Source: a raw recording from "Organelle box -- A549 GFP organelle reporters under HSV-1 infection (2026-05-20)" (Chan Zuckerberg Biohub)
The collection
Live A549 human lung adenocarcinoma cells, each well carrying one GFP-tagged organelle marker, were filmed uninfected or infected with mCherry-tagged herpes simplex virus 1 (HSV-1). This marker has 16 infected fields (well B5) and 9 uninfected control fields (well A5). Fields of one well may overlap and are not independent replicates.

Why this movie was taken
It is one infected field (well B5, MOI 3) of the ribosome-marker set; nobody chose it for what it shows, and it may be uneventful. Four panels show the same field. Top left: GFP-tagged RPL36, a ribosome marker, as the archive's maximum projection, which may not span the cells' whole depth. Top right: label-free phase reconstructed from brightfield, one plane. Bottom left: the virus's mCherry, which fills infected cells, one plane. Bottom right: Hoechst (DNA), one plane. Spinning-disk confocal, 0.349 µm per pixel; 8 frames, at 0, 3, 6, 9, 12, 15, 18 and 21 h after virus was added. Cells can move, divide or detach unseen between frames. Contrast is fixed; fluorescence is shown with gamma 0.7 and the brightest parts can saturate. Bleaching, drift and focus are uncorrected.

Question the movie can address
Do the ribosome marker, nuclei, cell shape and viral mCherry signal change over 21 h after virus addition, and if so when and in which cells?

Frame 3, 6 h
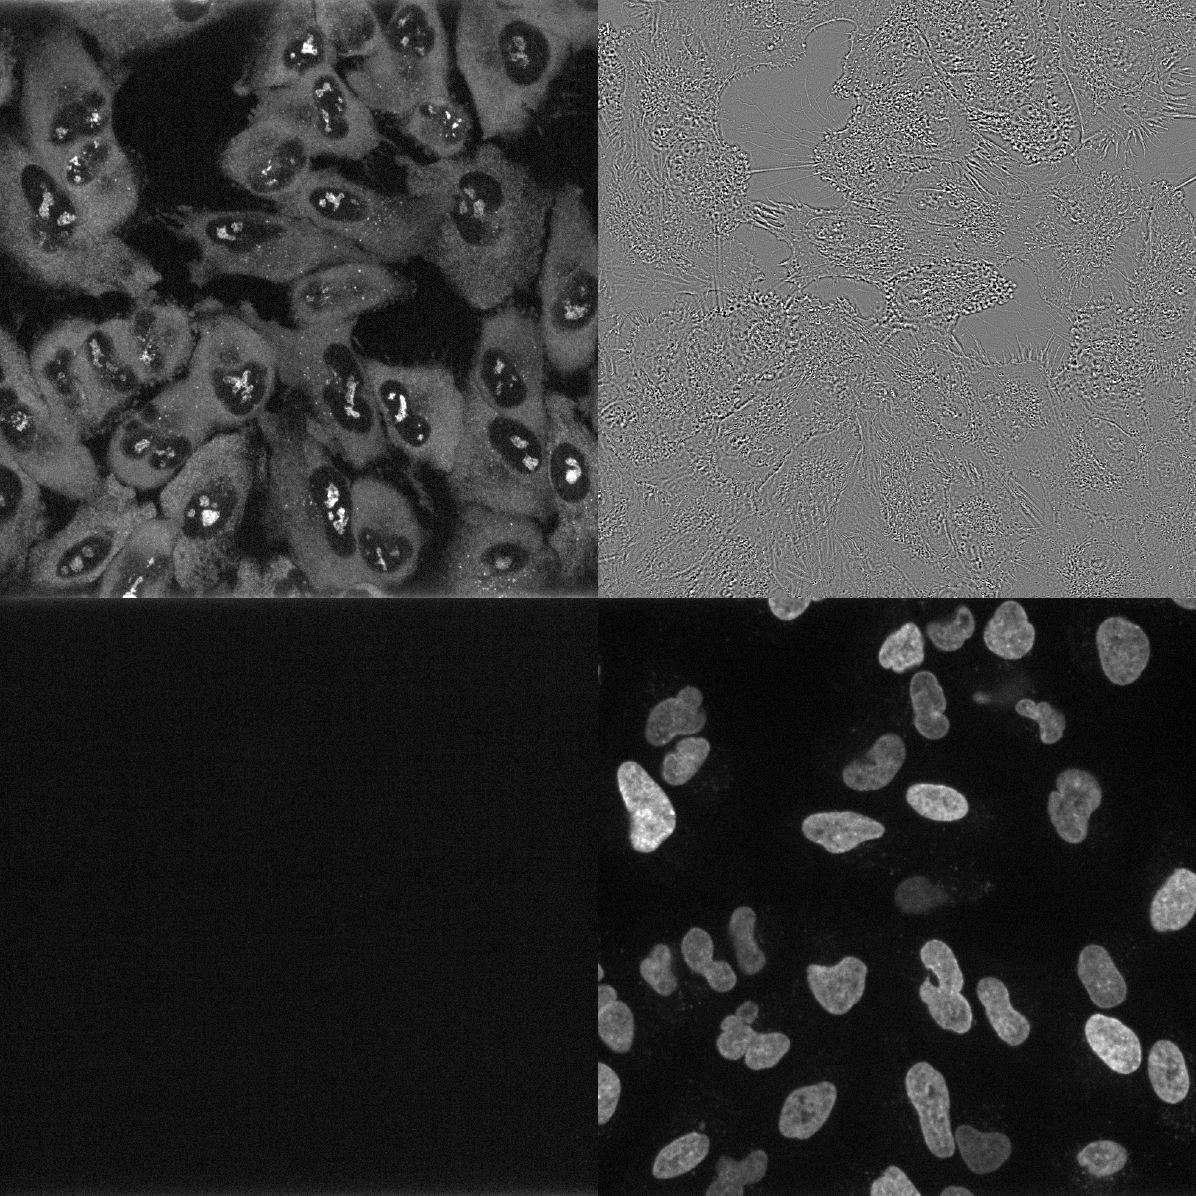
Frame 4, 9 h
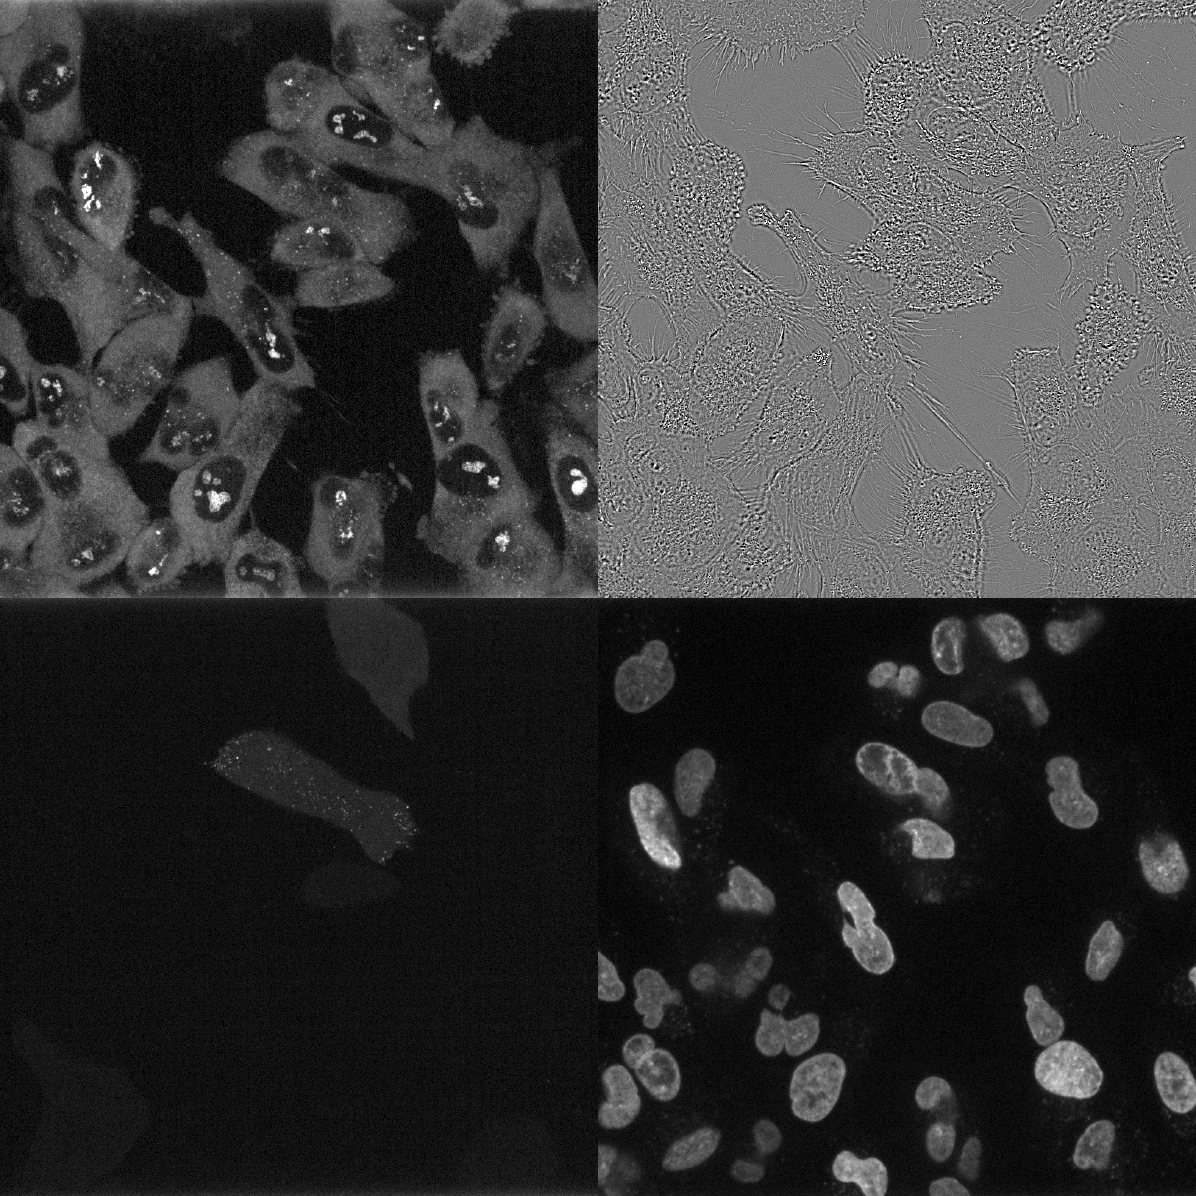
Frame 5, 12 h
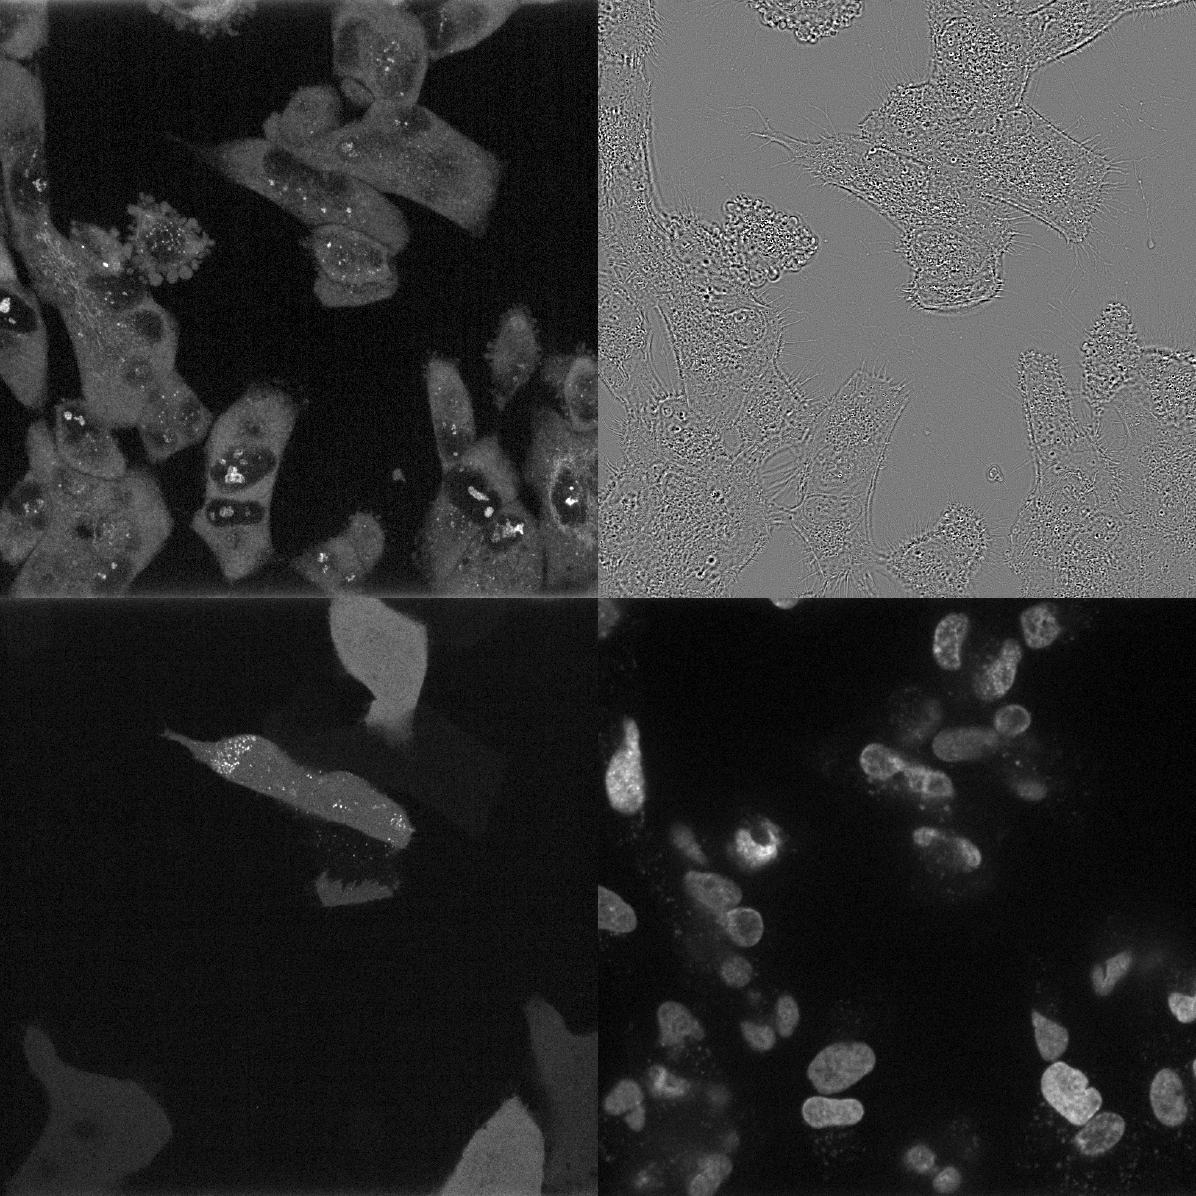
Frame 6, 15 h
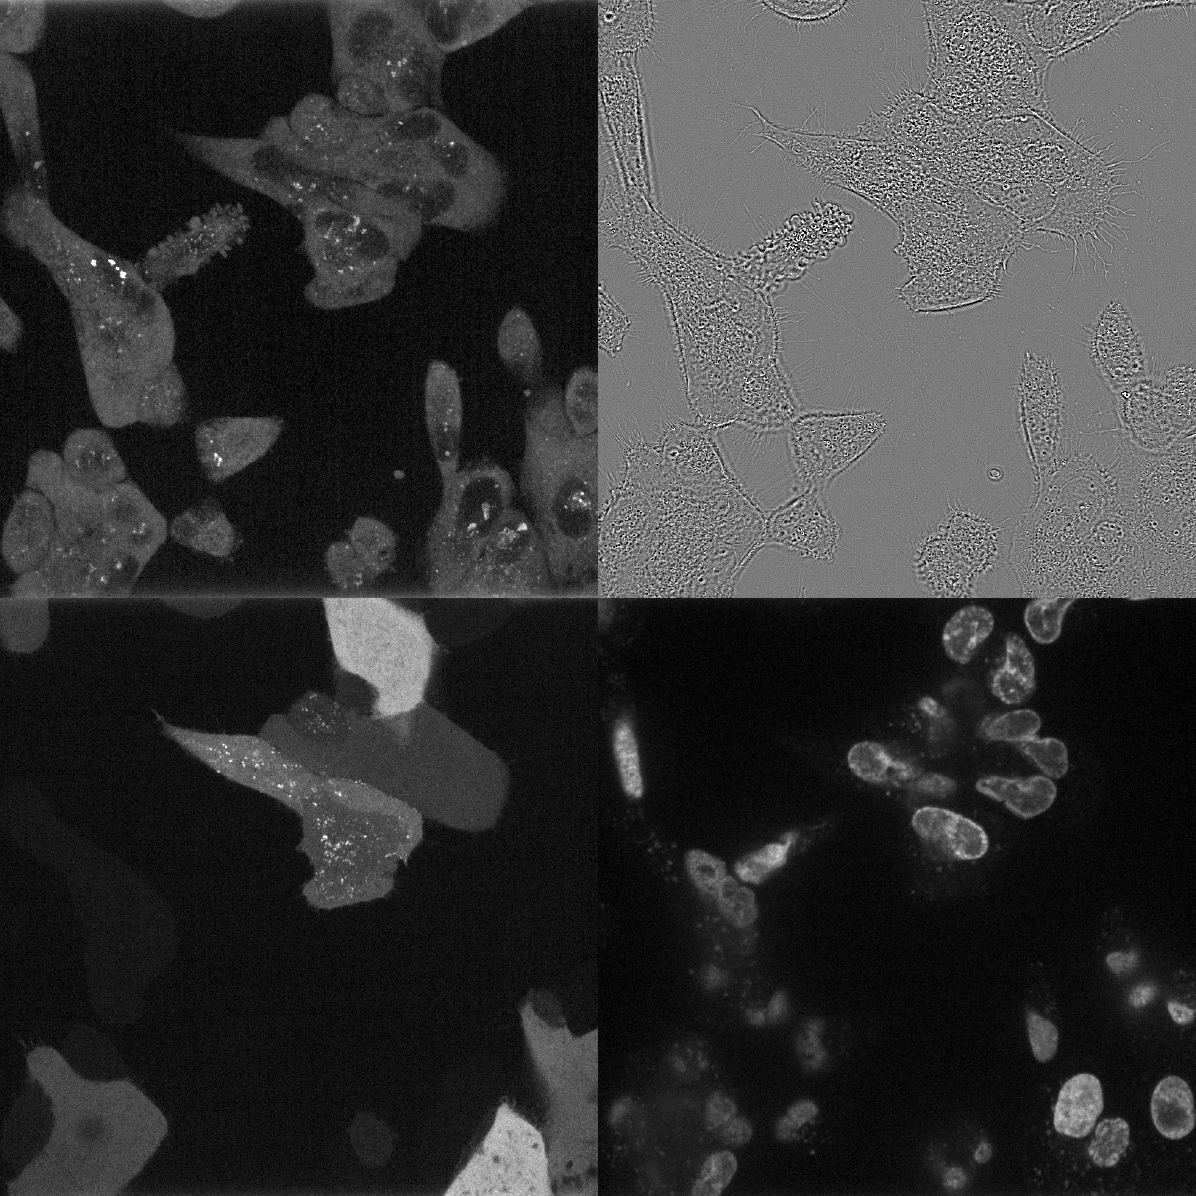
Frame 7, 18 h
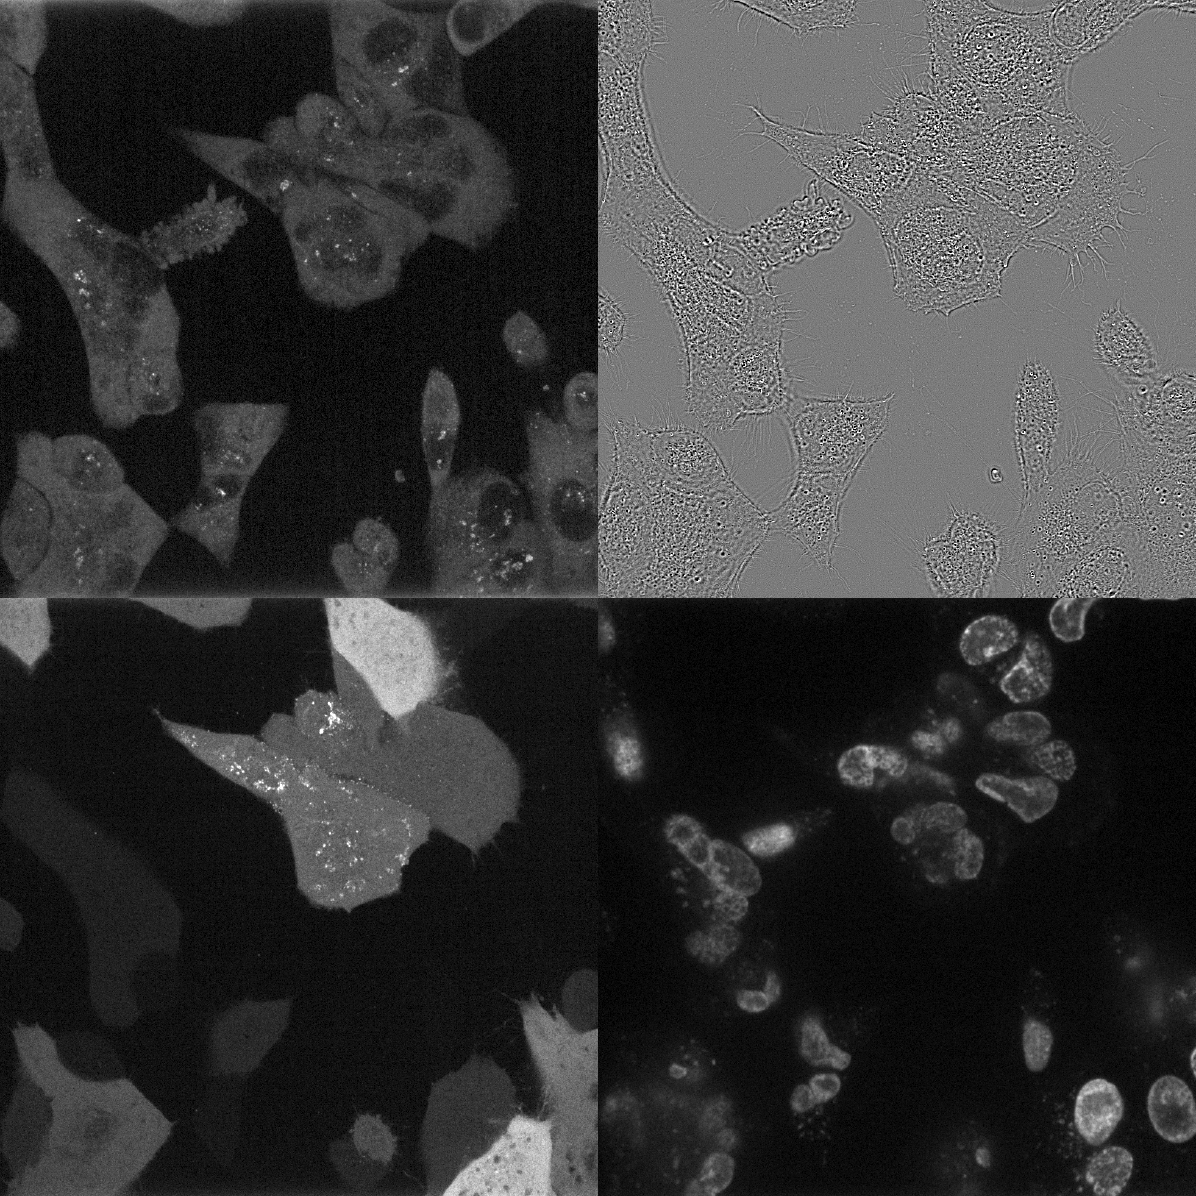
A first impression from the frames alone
Neighbours probably fuse before, or just as, viral reporter becomes detectable. Seen: left-hand cells with separate borders at 9 h form one continuous RPL36-filled body around several nuclei by 12 h, with no clear mCherry. At 15 h the body fills with faint mCherry at one even level. The broad upper cell likewise encloses three nuclei at 12 h while its mCherry is only faint. Established: HSV-1 cell fusion needs viral glycoproteins in cell membranes, usually made after immediate-early genes, while some syncytial strains can also fuse cells with glycoproteins carried in by virions. Inference: either the reporter badly under-reports viral expression in these cells, or a positive neighbour's or incoming virion's glycoproteins drove the merging and drew reporter-negative cells into a shared cytoplasm. That would let infection reach cells without a new entry event.

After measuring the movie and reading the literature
Do infected cells merge before reporter light appears?
In herpes-infected lung cells, two bodies holding several nuclei fill evenly with the virus's red reporter, but the film cannot show that the cells merged before the reporter came on, because the green marker used to judge merging often looks continuous across cells that are still separate.

The needed test, membrane continuity or dye exchange while the reporter is absent, cannot be run on this movie. The order of fusion and reporter is therefore untested. The visible events are partly confirmed in two bodies.

In the left group, cells with a dark border between them at 9 h become one RPL36-filled shape round several nuclei at 12 h. mCherry there at 12 h matches empty background (discs -2.4 to 1.3; empty -0.99 +- 0.78). At 15 h all seven discs read 9.9-14.8 and at 18 h 28.8-34.2, in one outline. The broad upper body is zero at 9 h and already 11.3-14.6 in all six discs at 12 h, so it supports 'just as', not 'before'. Fusion before the reporter thus rests on one body.

Evenness suggests shared cytoplasm by 15 h but does not prove it: 84 of 388 pairs of distinct bodies match as well at 15 h, and 49 of 689 match to the tighter 18 h range. Multinucleate red bodies appear in 3 of 3 other infected fields, all one well; 8 of 25 newly red bodies clearly hold two or more nuclei by eye, while an undercounting automated tally gives only 1 of 17 faint bodies. One control field shows none by eye, but lacks a sharing test.

GFP is a poor judge of fusion at 12 h. Border ratios have median 0.78 in 157 pairs with an mCherry step and 0.85 in 150 without (AUC 0.64). A lobe beside the left body stays GFP-continuous while mCherry falls from about 13 to 0. In two other fields the shapes look continuous across mCherry borders, but nuclei complicate those profiles.

Could the data handling produce the effect? Yes, in part: a GFP maximum projection can hide borders and stack overlapping cells, whereas mCherry and Hoechst are single planes, so a dark cell might lie off-plane; the lobe's nucleus is nevertheless visible in the Hoechst plane. Three-hour sampling hides order. Averaging and gamma do not explain the absent mCherry at 12 h.

Cause is untested. Incoming-virion fusion is unlikely on timing. Donor dilution is suggested in one other cell. Nucleolar change at 9 h does not establish infection. The best reading is known HSV-1 syncytium formation (nearest paper, PMC5962101) with reporter onset known to vary by more than 3 h. What would be new, fusion ahead of detectable reporter, remains possible for one body, about 25%.

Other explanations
(1) Left cells separate or overlapping in projection at 12 h, fused between 12 and 15 h: about 45% for that body; overlaps with the best explanation. For: GFP test AUC 0.64 and the GFP-continuous, mCherry-dark lobe. Against: lost dark border.
(2) Infected cells fused while the reporter was below detection: about 35% for that body. For: small scattered RPL36 spots in the left nuclei at 9 h. Against: nucleolar score 0.007-0.029 lies within the uninfected 10-90% range 0-0.112, so it does not show infection.
(3) A positive donor diluted into negative neighbours: suggested in 1 place, the lower cell of the upper cluster (near-dark with a bright edge at 12 h, similar to its bright neighbour at 15 h: 179 and 201). Unlikely for the two named bodies, whose signal rises throughout with no visible donor; an off-field or detached donor is not excluded.
(4) Fusion by incoming virions: below 5%. Reported within 30-45 min to 3 h; borders here persist to 6-9 h. Not tested.
(5) Multinucleate from the start or no sharing at all: about 10%; separate cells are visible at 6-9 h, but nuclei cannot be tracked surely at 3 h spacing.

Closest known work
Nearest: PMC5962101 (opened, passages): HSV-1 fusion scored by ZO-1/DAPI and flow cytometry at 12-24 h; the syncytial gB mutant A855V prefers to fuse with adjacent uninfected cells. Same: multinucleate bodies by about 12 h and recruitment of negative neighbours. Differs: Vero cells, fixed endpoints, no reporter order. Left as new: only the order of fusion and reporter in live A549 cells, which this movie does not resolve.
PMC1779275 (opened, passages): ANG path virions fuse nectin-2 CHO cells in cycloheximide by 3 h; far earlier than here.
PMC10892784 (opened, passages): gB changes in ANG, syncytia and fusion from without; no live reporter.
PMC5671993 (opened, passages): mCherry onset differs between cells by more than 3 h at MOI 5; nuclear CMV reporter.
PMC13556964 (opened, passages): review; infected cells fuse with adjacent uninfected tumour cells.
PMC7948757 (opened, passages): ICP0/gC reporters at MOI 3, wide single-cell variation; no hits for syncytia.
PMC10675736 (opened, passages): syncytia by ZO-1 at 24 h.
PMC3019417 (abstract only): nucleolar redistribution in HSV-1.

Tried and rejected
GFP border dip as a fusion test: weak, AUC 0.64. Nucleolar RPL36 as a reporter-independent infection marker: not calibrated. Automated nuclei-per-body count: undercounts; its low values are reported as evidence against generality. Hidden faint mCherry at 12 h: none by disc or mask averaging, while bodies of 11-15 units are detected easily. First overlay had 8-bit wraparound colours, redone. Corrected from the earlier draft: the claim that neighbouring bodies commonly differ severalfold is replaced by measured chance matches.

